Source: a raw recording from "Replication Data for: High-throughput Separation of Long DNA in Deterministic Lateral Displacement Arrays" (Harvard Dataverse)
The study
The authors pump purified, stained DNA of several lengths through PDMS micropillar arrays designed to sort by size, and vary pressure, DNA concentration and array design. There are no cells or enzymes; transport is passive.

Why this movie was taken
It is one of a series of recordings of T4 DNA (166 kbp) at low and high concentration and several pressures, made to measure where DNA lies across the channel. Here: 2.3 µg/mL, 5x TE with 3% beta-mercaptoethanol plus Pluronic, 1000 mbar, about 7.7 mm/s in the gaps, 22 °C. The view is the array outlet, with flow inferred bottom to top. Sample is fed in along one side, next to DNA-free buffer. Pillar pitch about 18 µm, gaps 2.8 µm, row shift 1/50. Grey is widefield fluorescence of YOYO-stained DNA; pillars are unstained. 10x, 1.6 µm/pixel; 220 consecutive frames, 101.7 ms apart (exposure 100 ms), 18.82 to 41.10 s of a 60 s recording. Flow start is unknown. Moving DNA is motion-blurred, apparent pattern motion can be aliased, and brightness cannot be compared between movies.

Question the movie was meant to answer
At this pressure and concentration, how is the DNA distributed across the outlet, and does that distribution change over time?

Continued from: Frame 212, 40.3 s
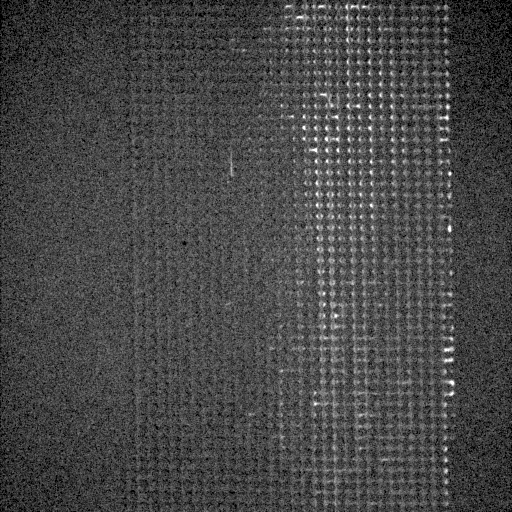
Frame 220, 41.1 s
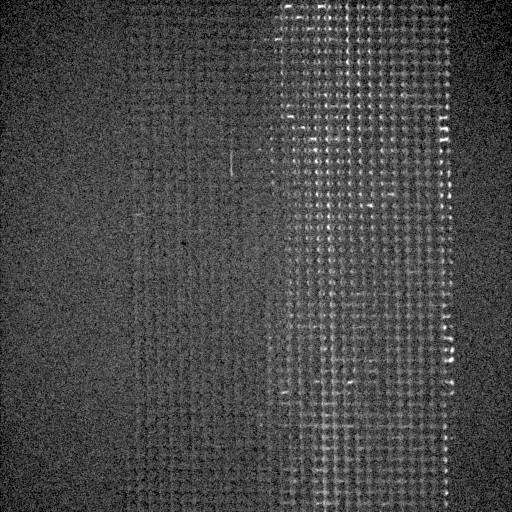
At the end of this recording DNA still exits in the mid-channel band and wall strip. Over about 22 s the average profile across the channel did not move: in the downstream third of the view its centre stayed within about 0.05 column between the first, middle and last thirds of the recording. What fluctuates is which lanes hold a molecule at a given moment. By 41.1 s core lanes in mid-view had dimmed slightly and two lanes had refilled upstream, within that scatter.

One core lane gave another traverse. A run of about eight rows at 40.6 s was continued by about eight more at 40.7 s, probably one molecule or small clump averaging over 1.5 mm/s.

Beside the opposite wall, a spot at 41.0 s was replaced by one about four rows downstream at 41.1 s. One molecule advancing slowly, near 0.7 mm/s, could explain this, as could two molecules.

The most upstream wall pair weakened from 40.9 s and the rest of its group by 41.1 s, following a fall in arriving DNA from 40.8 s. The tethered streak held. Without knowing the sample side, the steady pattern alone cannot establish displacement, but the column changes seen toward the wall show that part of the DNA is not being bumped.

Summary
Pressure drives T4 DNA through tilted pillar rows. Relaxed coils, probably 2 to 3 µm across, should be bumped sideways, but flow probably deforms them. From 18.8 to 41.1 s, DNA left mainly in a mid-channel band and a strip along one wall, with weaker signal between and a nearly empty opposite half. Molecules or small clumps crossed as runs of spots, at 19.6 to 19.7 s, 24.6 to 24.7 s and 40.6 to 40.7 s among others. Typical advance is about 2.5 to 3 mm/s, with single tracks from about 1.5 to 5 mm/s, below gap speed, as expected if DNA slows between rows. Lanes brightened and dimmed independently of their neighbours, so supply looks like chance arrival of separate molecules rather than broad packets. Some molecules stepped one column toward the wall strip. Upstream wall sites followed the DNA arriving along the wall, whereas clumps crept through outer wall pockets for seconds. One streak, probably tethered, stretched DNA, stayed put.

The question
The movie answers the distribution part. DNA occupies roughly half the width: a mid-channel band about 11 columns from the wall strip, the strip itself, and only scattered molecules opposite. The pattern fluctuates within fractions of a second but does not drift; the average profile in the downstream third of the view stays within about 0.05 column across the recording. Displacement is only partly resolved. The columns lean away from the wall strip, yet column changes between exposures go toward it, so part of the DNA zigzags like undisplaced molecules. Companion recordings put the band's peak about 15 columns from that wall at 50 and 100 mbar, without a bright wall strip, and about 6 at 2000 mbar. Displacement that weakens with speed would explain this if sample enters along that wall, which is likely from the lean but not stated. An unknown flow start leaves earlier changes unseen.

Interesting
First, cross-flow patches recur at fixed sites, partly the same ones at 2000 mbar, but last about one exposure. In the upstream half they are preceded by DNA in one column and followed by DNA in the next toward the wall, so many are probably column changes. I am fairly confident there, less so for the sparse-edge sites downstream. Faster imaging of sparse DNA would test it.

Second, upstream wall sites dim about 0.1 to 0.2 s after the wall supply does (clearest at 22.2 s), so they probably store little DNA. Outer pockets farther downstream do: a clump crept about ten rows from 33.6 to 38.4 s, near 35 µm/s. Stagnation zones between pillars are known in square arrays with more concentrated DNA (PMC10893274). Switching to DNA-free buffer would measure the retention.

Third, the streak keeps its length: about 40 µm bright, then 20 µm some three times fainter. I am fairly confident of a tether, less of a single T4 molecule. It is absent from the companion recordings, so it is not part of the device. Stopping flow should make it recoil.

